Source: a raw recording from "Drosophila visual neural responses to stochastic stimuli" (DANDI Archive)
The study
The authors altered ion channel expression in single cell types of the fly's motion-detection circuit and asked how the timing of the inputs to the direction-selective T4 and T5 cells relates to the speed tuning of motion detection. T4 (light edges) receives excitation from Mi1 and Tm3 and inhibition from Mi4 and CT1.

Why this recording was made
It is one of many two-photon recordings of Tm3 in control flies and in flies with slowpoke (a potassium channel) knocked down or overexpressed, so that responses can be compared. Nobody chose it for what it shows; it may be uneventful. Living female fly, optic lobe, RNAi against slowpoke in Tm3. One panel: GCaMP6f in Tm3 (grey, brighter when calcium rises), excited at 930 nm. Visual stimuli were used in the session, but what was shown during this clip is not stored. Mid-session excerpt (raw frames 5793-6572 of 11577), 4 averaged per frame, about 0.31 s apart, 0 to 59.69 s, assuming 13 Hz (the series header says 3 Hz). Frames appear already motion-corrected; 36 shifted raw frames were moved back, so black margins and jumps can occur. Stripes or uniform flicker are probably stray stimulus light. Smoothed 1 px, fixed contrast, enlarged 2x; scale not recorded; orientation may be rotated or mirrored.

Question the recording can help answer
Does Tm3 calcium fluorescence change during the clip and, if so, where, when and how fast?

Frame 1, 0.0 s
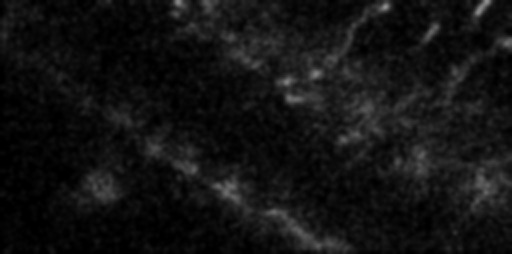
Tm3 is a columnar cholinergic neuron, repeated across the medulla, with arbors in layers M1, M5 and M9/10 (PMC6845231) and a further arbor in the lobula. From other work, light increments reach it through L1: brightening hyperpolarises L1, less inhibitory glutamate is released, and Tm3 depolarises. L1's synapse is not the whole story, because GABA receptors contribute and cells below L1 keep their light-on responses when they alone lose the glutamate receptor (PMC6845231). Voltage-gated calcium entry then drives acetylcholine release onto T4 dendrites in layer 10. Slowpoke is the BK-type potassium channel, opened jointly by depolarisation and calcium, so it normally helps end depolarisation. Knocking it down in Tm3 could prolong or reshape the calcium signal and so alter the timing of excitation to T4.

Here GCaMP6f outlines Tm3 processes as two roughly parallel, patchy bands with a nearly dark gap between them, probably arbors in separate layers joined by thin neurites that carry little indicator signal or leave the plane. Fine processes run out from one band, perhaps neurites leading to a third arbor layer, axons heading for the lobula or fibres from cell bodies; the frame cannot decide. The fluorescence is modest, and its brighter spots may reflect denser terminals or more indicator as easily as higher calcium. The close-up shows only diffuse patches, so this is a starting level, not evidence of rest or response.

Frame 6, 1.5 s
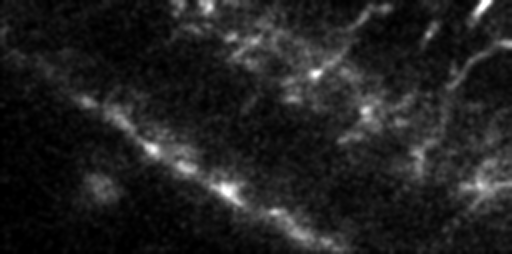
Tm3 calcium rises in many columns almost together, which suggests a shared drive such as brightening over a wide part of the visual field, although the stimulus is unknown. The arbors first dim slightly by 0.3 s, perhaps the tail of an earlier response, then stay low until 0.9 s. GCaMP6f fluorescence then climbs steeply in the compact band at 1.2 s and further at 1.5 s, to about twice its starting level, with no peak yet. The broader band and its fine processes gain most of their signal in the last step. This apparent lag is only about one frame, too short to establish a sequence between layers.

The isolated round patch beside the compact band, perhaps a cell body, also brightens, but only by about a third. A global light or laser change would lift both by the same factor, so it cannot explain the arbor rise. The patch may be gaining calcium more slowly than the thin arbors, or sharpening with a small focus shift. Depolarisation opening calcium channels in the arbors is the likeliest cause, and would increase acetylcholine release; slowpoke's influence cannot be judged from the rise alone.

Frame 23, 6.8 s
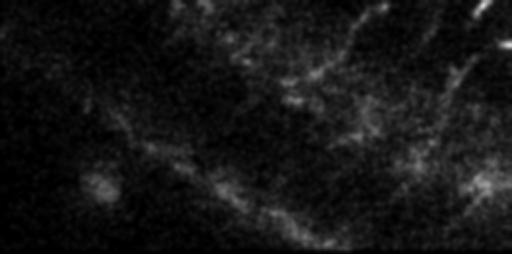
Tm3 calcium stays raised for about four and a half seconds and then drops. The compact band remains bright from 1.5 s, dips slightly at 3.4 s and weakens only a little by 5.8 s, then loses roughly half its signal by 6.8 s along its whole visible length. The broader band also dims, but less evenly. The round patch joins in, more slowly and weakly: it is brighter from about 2.8 to 5.5 s and has lost about a fifth by 6.8 s. If it is a cell body, its calcium may follow the arbors in damped form, although a small focus change may contribute. Laser loss is still unlikely, because it would dim both by the same fraction.

GCaMP6f usually decays within a fraction of a second to about a second, so the plateau needs continued calcium entry. A single long brightening is a poor explanation: full-field flashes of 5 s give only a transient Tm3 response (PMC6845231), and a control fly in this series loses half its signal within about a second while the light is still on. Closely spaced brightenings that blur together, for instance from a moving or flickering pattern, fit better. The drop fits the end of that drive, with calcium then pumped out of the arbors. A control fly also holds plateaus of about this length in another stretch of stimulation, so the plateau need not reflect less slowpoke.

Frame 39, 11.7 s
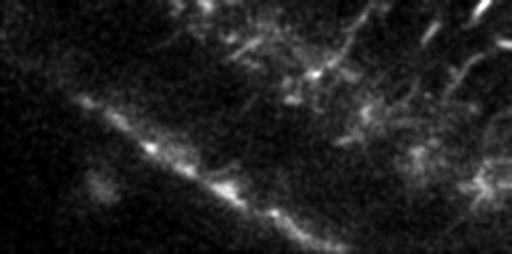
Tm3 returns to low calcium for roughly four seconds and then responds again in many columns together. The compact band stays dim from 6.8 s, with a small partial brightening around 9.2 s that is close to the flicker and small focus changes, and reaches about its lowest level at 10.8 s. By 11.7 s it is more than twice as bright along most of its visible length, with hot spots that are probably dense arbor swellings. The broader band and fine processes gain too, somewhat later, while the round patch brightens by only about a fifth, so a laser or display change cannot explain the rise; a focus shift may sharpen some processes.

The two rises are about 10 s apart, which fits stimulus periods alternating with rest over a wide field, although one repeat cannot prove a rhythm. Probably inhibition from L1 is lifted again and calcium re-enters the depolarised arbors. The steep recovery shows that Tm3 remains responsive after its earlier plateau, despite the slowpoke knockdown.

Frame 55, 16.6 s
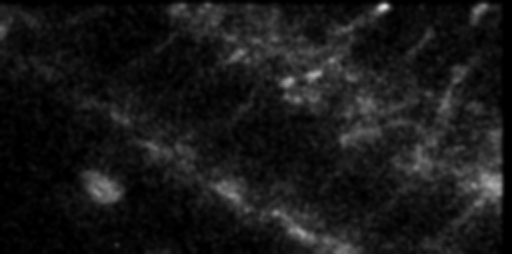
Tm3 keeps its arbor calcium signal raised for about five seconds and then ends its second response. The compact band sags by nearly a fifth by 13.2 s and recovers by 14.5 to 15.1 s along much of its length, with the broader band, the edge of the tissue and the round patch partly following; this could be fluctuating calcium entry, though small focus changes are possible. The signal is still high at 15.7 s, so closely repeated responses or continued depolarisation probably sustain it.

Two separate events follow. At 16.0 s the imaged plane shifts: fine processes break into different segments and the round patch becomes about a third brighter and sharper, as a cell body entering the plane would. The compact band is nearly as bright as before at that moment. It loses its signal only afterwards, falling by about 40% from 16.0 to 16.6 s while the cell body stays bright, and the broader band dims too. The later timing makes a real fall in calcium likely, although the new plane leaves its exact size uncertain. The fall comes about ten seconds after the previous one.

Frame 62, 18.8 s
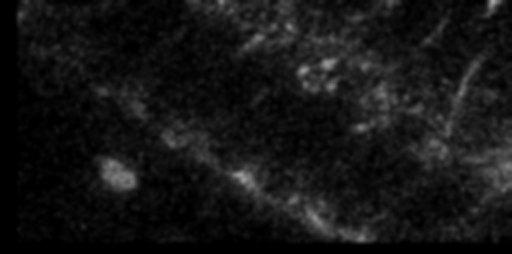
Tm3 shows no sustained calcium rise across columns over these two seconds. The compact band stays modest along its length. Around 17.8 to 18.2 s it brightens by about a fifth for two frames, with the edge of the tissue and one bouton-like spot gaining similarly; this slightly exceeds the usual flicker, but it is brief, the cell body hardly gains, and it comes just before a movement, so it may not be calcium. Because the signal stays subdued, the drop at 16.6 s did include a real fall in arbor calcium. The plane may still differ from the bright phase, so its size remains unknown. A likely cause is that excitatory drive has been withdrawn, leaving pumps to hold calcium low.

The broader band resolves into a small ring of bright spots, probably presynaptic swellings of one or a few columnar arbors, which persists without a clear upward trend. At 18.5 s everything smears and the fine process appears doubled, then all structures sharpen together in a displaced position. Brain movement or imperfect alignment explains this better than calcium, so the thin neurite's clearer course at 18.8 s is not evidence of activity.

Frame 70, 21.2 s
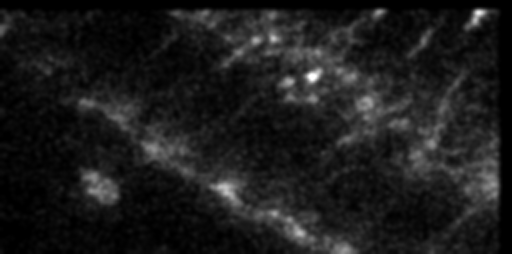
Tm3 arbor calcium stays low until 20.9 s, then probably begins a third rise shared across columns. The compact band only flickers for about two seconds, then brightens by more than a third along most of its visible length within one frame at 21.2 s. The broader band gains less and unevenly, mainly in one spot of the bouton-like ring that had already been fluctuating.

The likely cause is renewed depolarisation opening calcium channels in many columns. However, the brain image jumps in the same frame and new stretches of fine process appear, so a changed plane could supply part of the gain. The probable cell body brightens by only about a tenth, which argues against brighter laser light but not a focus shift.

This onset follows the earlier two by about 10 s each, so the slow rhythm now rests on three events. Either a periodic wide-field stimulus or movement locked to it could produce that timing; whether the signal holds should help separate them.

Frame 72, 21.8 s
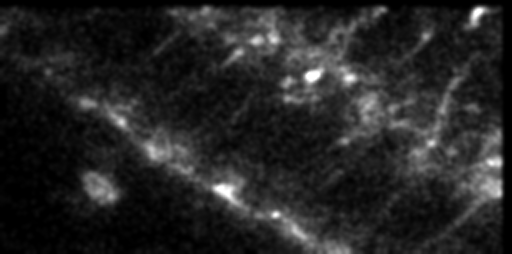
Tm3 calcium goes on rising in both arbor layers, so the third response holds and grows over its first 0.6 s rather than vanishing as a one-frame jump would. The compact band gains about another third, to nearly twice its resting level, with hot spots standing out at 21.8 s. The broader band gains by a similar fraction: its bright bouton-like spot and a neighbouring one strengthen, and the arbor cluster at the edge of the imaged tissue is higher by 21.5 s and stays high. Continued calcium entry into depolarised terminals, with GCaMP6f's finite rise time, would produce this build-up.

Sharper focus may supply some of the last step, because thin neurites and the probable cell body also become crisper, and the cell body brightens by nearly a fifth. The cell body was about as well in view at 16.6 s, yet the compact band was then dim and is now bright. Band brightness is therefore not simply tied to the cell body's focus, which favours a real calcium rise, although tissue tilt could differ. Whether a plateau follows is still unknown.

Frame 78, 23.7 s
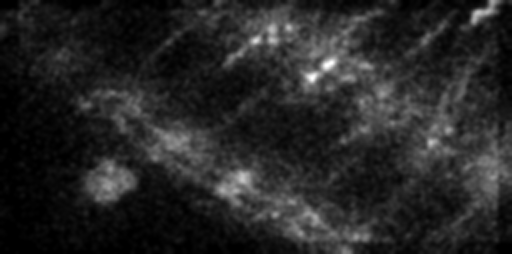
Tm3 holds its raised arbor calcium until at least 23.1 s, so the third response has become a plateau of about two seconds, like the start of the earlier two. The compact band and its strongest swelling fluctuate without a clear trend, while the broader band keeps its bright bouton-like spot. Meanwhile the probable cell body brightens by about 40% between 22.2 and 23.4 s without growing in outline. It may be accumulating calcium more slowly than the thin arbors, as its larger volume would allow, or drifting into better focus; one cell cannot decide. Continued calcium entry, probably from closely repeated depolarisation, would sustain the arbor plateau and keep acetylcholine release elevated. The compact band is slightly dimmer at 23.4 s, too small and brief a change to call a decline.

At 23.7 s the brain probably moves within the averaged frame and overlays two positions, perhaps with a change of depth. The compact band spreads into a wider, dimmer mesh, the cell body looks larger, and the bright bouton and a thin neurite appear doubled. The lower peak brightness therefore does not show that Tm3 has ended its response.

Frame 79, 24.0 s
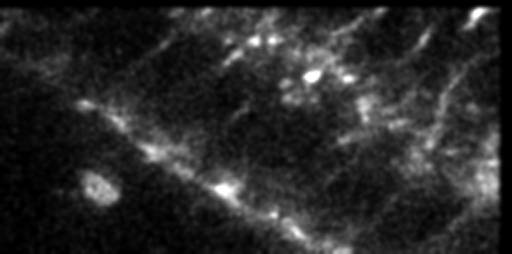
Tm3 most likely still holds its arbor calcium high, and its third response has now lasted nearly three seconds. The compact band is again a narrow strip with bright swellings along most of its visible length. In the broader band the doubled bouton is a single bright spot, beside its ring of fainter ones. The probable cell body also becomes smaller and crisper. Everything sharpening together within one 0.3 s step means the brain returned close to its earlier position and depth, so the gain is not a fresh burst of calcium entry. This supports reading the dim mesh at 23.7 s as movement, perhaps from the fly's muscles, rather than as the neurons ending their response.

Continued or closely repeated depolarisation probably still feeds calcium into the terminals and sustains acetylcholine release. The strongest swelling looks very bright, but sharper focus could explain that, so a further rise cannot be claimed. The cell body is slightly brighter than just before the movement, so its slow gain has survived the return to the same view.

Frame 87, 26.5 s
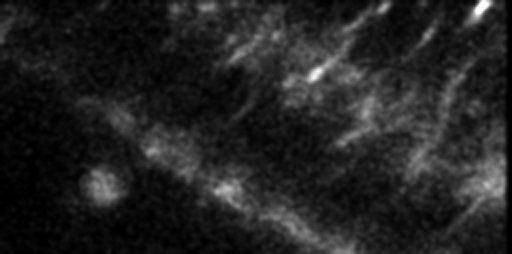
Tm3 holds its arbor calcium signal high until about 26.2 s, then the third response probably begins to end. The compact band keeps its bright swellings through roughly five seconds of plateau, wavering only slightly, before dimming along most of its length within one frame at 26.5 s. The edge arbor cluster also weakens, while some fine processes stay bright, so general light loss is unlikely. Withdrawn depolarisation and calcium clearance could explain this, but the depth has changed too: the cell body becomes rounder and softer, and neurites run further within the plane.

That cell body was already dimmer at 26.2 s while the band was still bright, so the two need not follow the same cause. The fall comes about ten seconds after the one at 16.6 s, strengthening the slow rhythm, though stimulus-locked movement remains possible. The spot I called a bouton now lies along a neurite, so some of its earlier brightness may have been a neurite crossing the plane.

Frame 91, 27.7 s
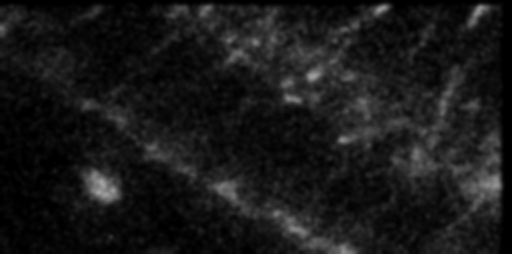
Tm3 arbor calcium keeps falling over this 1.2 s, so the end of the third response now looks real rather than mainly a change of depth. The probable cell body turns compact and crisp again by 26.8 s and then keeps nearly the same shape and brightness, yet the compact band continues to weaken along its length to 27.7 s. The broader band and edge cluster fade too, more unevenly. A decline spread over about a second suits depolarisation being withdrawn, calcium channels closing and pumps clearing the arbors, blurred by GCaMP6f's own decay; acetylcholine release onto T4 would probably fall with it. Whether reduced slowpoke slows this decay cannot be judged without a control.

The bright spot in the broader band outlasts much of its neurite's signal and sits again among smaller spots, so it is probably a swelling on that neurite, not merely a crossing as I suggested. Its fading by 27.7 s may be falling calcium, but a small depth drift could contribute.

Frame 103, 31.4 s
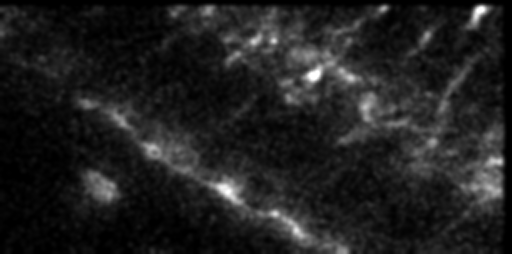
Tm3 arbors stay at low calcium until 30.8 s, then begin a fourth response shared across columns. The compact band only flickers after 27.7 s, so most of the previous decline was already over by then. It then brightens along most of its length between 30.8 and 31.4 s, with its swellings standing out. The broader band joins in the same step: its persistent bouton-like spot and neighbouring processes strengthen, as does the edge cluster. Renewed depolarisation and calcium entry, probably as L1's inhibition is lifted again, would explain this and raise acetylcholine release onto T4.

A curved process in the broader band and crisper neurites also emerge, so a plane shift probably adds to the gain. The probable cell body does not brighten with the arbors, which excludes more laser light. Four onsets about ten seconds apart now make a periodic drive much more convincing than spontaneous activity, although movement locked to the stimulus could still inflate each step.

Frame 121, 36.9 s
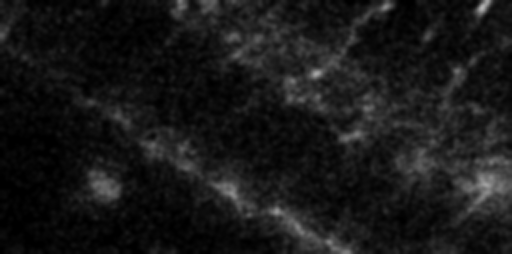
Tm3 sustains its fourth response for nearly five seconds, then loses much of its arbor calcium signal between 36.0 and 36.9 s. Its parts hold differently. The edge cluster stays level to 36.3 s, the compact band sags by about a tenth, and the bouton-like spot fades by about a quarter, mostly before 35 s. The probable cell body fades slowly over the same period, so the bouton's loss may be adaptation at that terminal or a slow drift in depth. The steady edge cluster still calls for continued or closely repeated depolarisation rather than one decaying transient. All three arbor regions are dimmer by 36.9 s, the compact band by about a third, while the cell body loses less than a tenth in that step, so lost laser light is unlikely.

This fall is easier to read than the earlier ones: the neurite joining the bouton keeps nearly the same course as both fade, so depth has probably changed less, though some blurring remains. Calcium channels closing and pumps clearing the arbors would explain it, with acetylcholine release onto T4 probably falling too. The curved process seen at 31.4 s is lost by 32.3 s while the bouton stays bright, so a plane shift probably did inflate that onset.

Four falls about ten seconds apart, matching the onsets, suggest a drive on for roughly half of each cycle.

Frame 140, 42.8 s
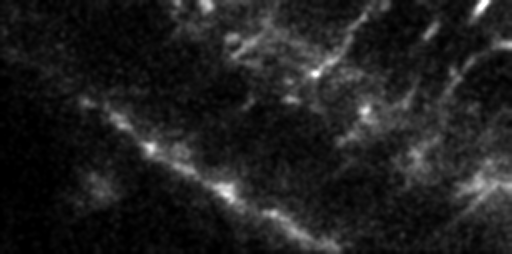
Tm3 rests at low arbor calcium for about four seconds, then starts a fifth response shared across columns after 40.9 s. The compact band flickers around its low level and is little changed by 40.9 s, with blurring around 40.0 s. It then climbs more gradually than at the previous onset: it is nearly twice as bright by 41.8 s along most of its length and still creeping up at 42.8 s, so most of the rise takes over a second instead of about one frame. Channels reopening on renewed depolarisation would cause it; a drive that builds up, or starts less evenly across columns, could slow it.

The broader band rises with it. The bouton-like spot and a second swelling both start at 41.2 s, the swelling gaining steadily until it stands out at 42.8 s. That could be slower local calcium entry or a change of depth, because a curved neurite and crisper processes also appear.

The probable cell body had already faded during the rest and stays faint and diffuse as the arbors brighten. This again excludes brighter laser light, and at this onset it gives no sign of a sudden movement that could imitate a rise. Periodic drive is now well supported; the true size of each calcium step is less certain.

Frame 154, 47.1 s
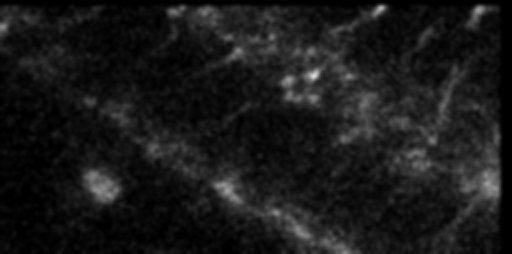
Tm3 sustains its fifth response to about 46.2 s, then loses arbor calcium signal over roughly the next second, again about ten seconds after the previous fall. During the plateau the compact band does not decline but gains about 15% between 43 and 46 s, so calcium entry is at least maintained, although drifting depth could add to the gain. It then weakens by 46.5 s and further by 47.1 s, losing about 40%. Withdrawn drive, closing calcium channels and clearance by pumps would probably produce this and reduce acetylcholine release onto T4.

The probable cell body brightens unevenly from 44.3 s, jumping at 45.8 s while the band stays strong, and looks similar at 46.5 and 47.1 s while the band keeps fading. The band's decline is therefore unlikely to be depth alone. Its largest swelling outlasts the stretch beside it, perhaps because it is thicker or richer in indicator.

Depth changes too: the brain shifts, the neurite leading to the bouton is lost, and a ring of swellings reappears as in the low phase at 18.8 s. Movement near the end of a response has now recurred, so the true size of the fall stays uncertain.

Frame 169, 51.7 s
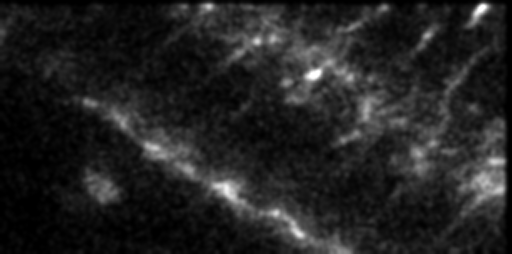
Tm3 calcium settles over about two seconds, stays low to 51.1 s, then rises in a sixth response shared across columns by 51.7 s. The compact band loses about another fifth from 47.1 to 49.2 s while the ring of swellings keeps a similar shape. This tail may be calcium clearance outlasting GCaMP6f's usual decay, but the probable cell body fades over the same seconds, by nearly a fifth at 49.2 s and more by 51.1 s, so a slow depth drift could supply part of it. A control fly shows a similarly slow tail after its responses, so less slowpoke is not needed to explain it.

The rise takes at most 0.6 s and lights the compact band along most of its length, together with the edge cluster and the bouton-like spot. Renewed depolarisation reopening calcium channels is the likely cause, raising acetylcholine release onto T4. The spot's ring neighbours gain much less, and the band narrows as neurites sharpen, so a depth change probably adds to the step. The cell body, dim by 51.1 s, brightens by less than a fifth while the band doubles, so brighter laser light is excluded. Six onsets about ten seconds apart strongly support periodic drive.

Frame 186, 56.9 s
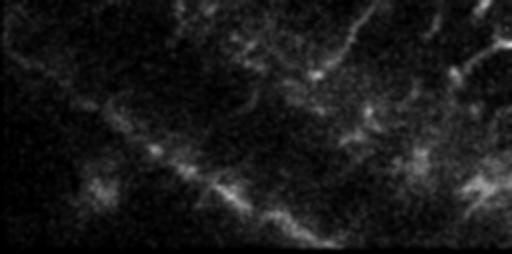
Tm3 sustains its sixth response for about four and a half seconds, then loses arbor calcium signal between 56.0 and 56.9 s, again about ten seconds after the previous fall. The compact band sags by about 15% near 53 s, recovers within a second, and is as bright at 56.0 s as at the start. Its beaded look at 54.2 s and its return to a narrow strip by 56.0 s probably reflect movement or depth, since the bouton's ring neighbours also blur. Closely repeated or continued depolarisation would sustain such a plateau.

The compact band, edge cluster and bouton-like spot then all dim. The bouton's neurite keeps nearly the same course, which favours closing calcium channels and clearance, with less acetylcholine release onto T4 likely. However, the probable cell body, brightest around 55.4 s, loses over a third of its signal and spreads by 56.9 s, and another neurite gains a bright stretch and swelling. The gain excludes general light loss, but together they show that depth changed, so this fall alone is weak evidence for the size of the calcium drop. Six falls now match six onsets, supporting a drive on for roughly half of each cycle.

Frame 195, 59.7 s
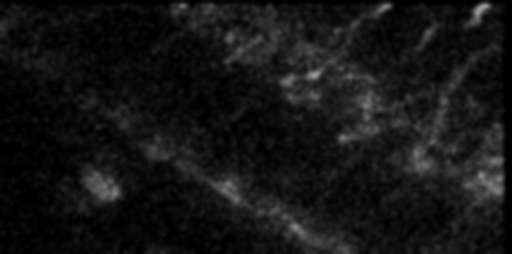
Tm3 arbor calcium settles back to its low phase, and the clip ends before another response. The fall has two parts. Around 57.2 s the compact band smears, and from 57.5 s the probable cell body is suddenly crisp and half as bright again while the bouton's ring neighbours return, so movement or a depth change probably supplies part of the early loss. The compact band nevertheless keeps weakening through that return, by about a third from 57.2 s to its lowest near 58.8 s. Pumps clearing residual calcium after channels close would suit this tail, but the cell body also fades by about a fifth between 57.5 and 59.1 s, so drift may share in it. Later small changes, including the edge cluster's neurite becoming clearer at 59.7 s, do not amount to a new rise.

Over the minute, Tm3 fluorescence rose about twofold in both arbor layers across many columns, usually within a second, held for four to five seconds, and fell over one to two seconds, every ten seconds. A periodic wide-field drive is the likeliest cause. Movement near the ends of several responses blurs the amplitude of single steps. A control fly and a slowpoke-overexpressing fly in this series show similar ten-second cycles, so the cycle does not depend on the knockdown.

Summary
Tm3 neurons carry light-increment signals across the medulla. From other work, brightening releases them from inhibition, much of it L1's glutamate (PMC6845231), calcium enters their arbors, and acetylcholine excites T4. Here Tm3 arbor calcium, reported by GCaMP6f, rose six times, with onsets near 0.9–1.5, 11.1–11.4, 20.9–21.8, 31.1–31.4, 40.9–42.3 and 51.1–51.7 s. Each rise roughly doubled the fluorescence along the compact band and, less evenly, through the broader band. Each held for four to five seconds, then fell to half near 6.5, 16.6, 26.8, 36.6, 46.8 and 56.9 s, sometimes with a faint tail.

A periodic wide-field drive, on for about half of each ten-second cycle, is the likeliest cause. A single long brightening fits poorly: full-field flashes of 5 s give only transient Tm3 responses (PMC6845231), and a control fly in this series loses half its signal within a second while the light stays on. Each plateau is therefore probably many brightenings blurred together, as a moving or flickering pattern would give. The same control fly at other times, and a slowpoke-overexpressing fly, show similar ten-second cycles, with falls that look alike at 0.3 s sampling. The knockdown is not needed to explain the plateau; a finer effect of slowpoke cannot be judged from one fly per condition.

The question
Yes, with limits on amplitude. Tm3 fluorescence changes in both arbor layers together: the compact band is dim at 0.0, 18.8 and 59.7 s and bright along its length at 24.0 and 42.8 s. Most rises take about 0.3–0.9 s, the fifth about 1.3 s; the plateau lasts four to five seconds and the main fall one to two. The cycle repeats every ten seconds. These times assume 13 Hz; at the header's 3 Hz all would be about four times longer. Laser change is excluded because the probable cell body changes by a different amount and at different times. Depth shifts often come near the ends of responses, yet the band rises about twofold in every cycle whether the cell body is faint or bright, so most of the change is calcium. The falls at 26.8–27.7 and 36.0–36.9 s, when depth looked steadier, are the best single examples. Exact amplitudes, layer delays and stimulus latency remain unresolved.

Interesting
1. Tm3 holds calcium for four to five seconds although steps of light normally evoke a transient. The plateau's slope varies: the compact band sags slightly at 32–36 s but climbs at 43–46 s. Repeated brightenings are the likeliest cause, with moderate confidence. Steps, flicker and moving patterns in control and knockdown flies, with voltage imaging, would test this.

2. The probable cell body brightens by about half during the first response and dims afterwards, and gains about 70% between 20.9 and 24.6 s, lagging the arbors by two to three seconds. It then fades until about 41 s and stays faint through the fifth onset. Slow somatic calcium may add to a depth drift; neither alone is established. Confidence is low. A calcium-insensitive second fluorophore and fast volume imaging would test this.

3. In the broader band, one bouton-like spot rises about twofold in every cycle while its ring neighbours gain only a third to a half. A second swelling also rises about twofold each time. Calcium entry may differ among terminals or columns. Repetition makes chance unlikely, but overlap and depth could still bias it, so confidence is low to moderate. Sparse labelling, local stimuli and ratiometric volume imaging would help.

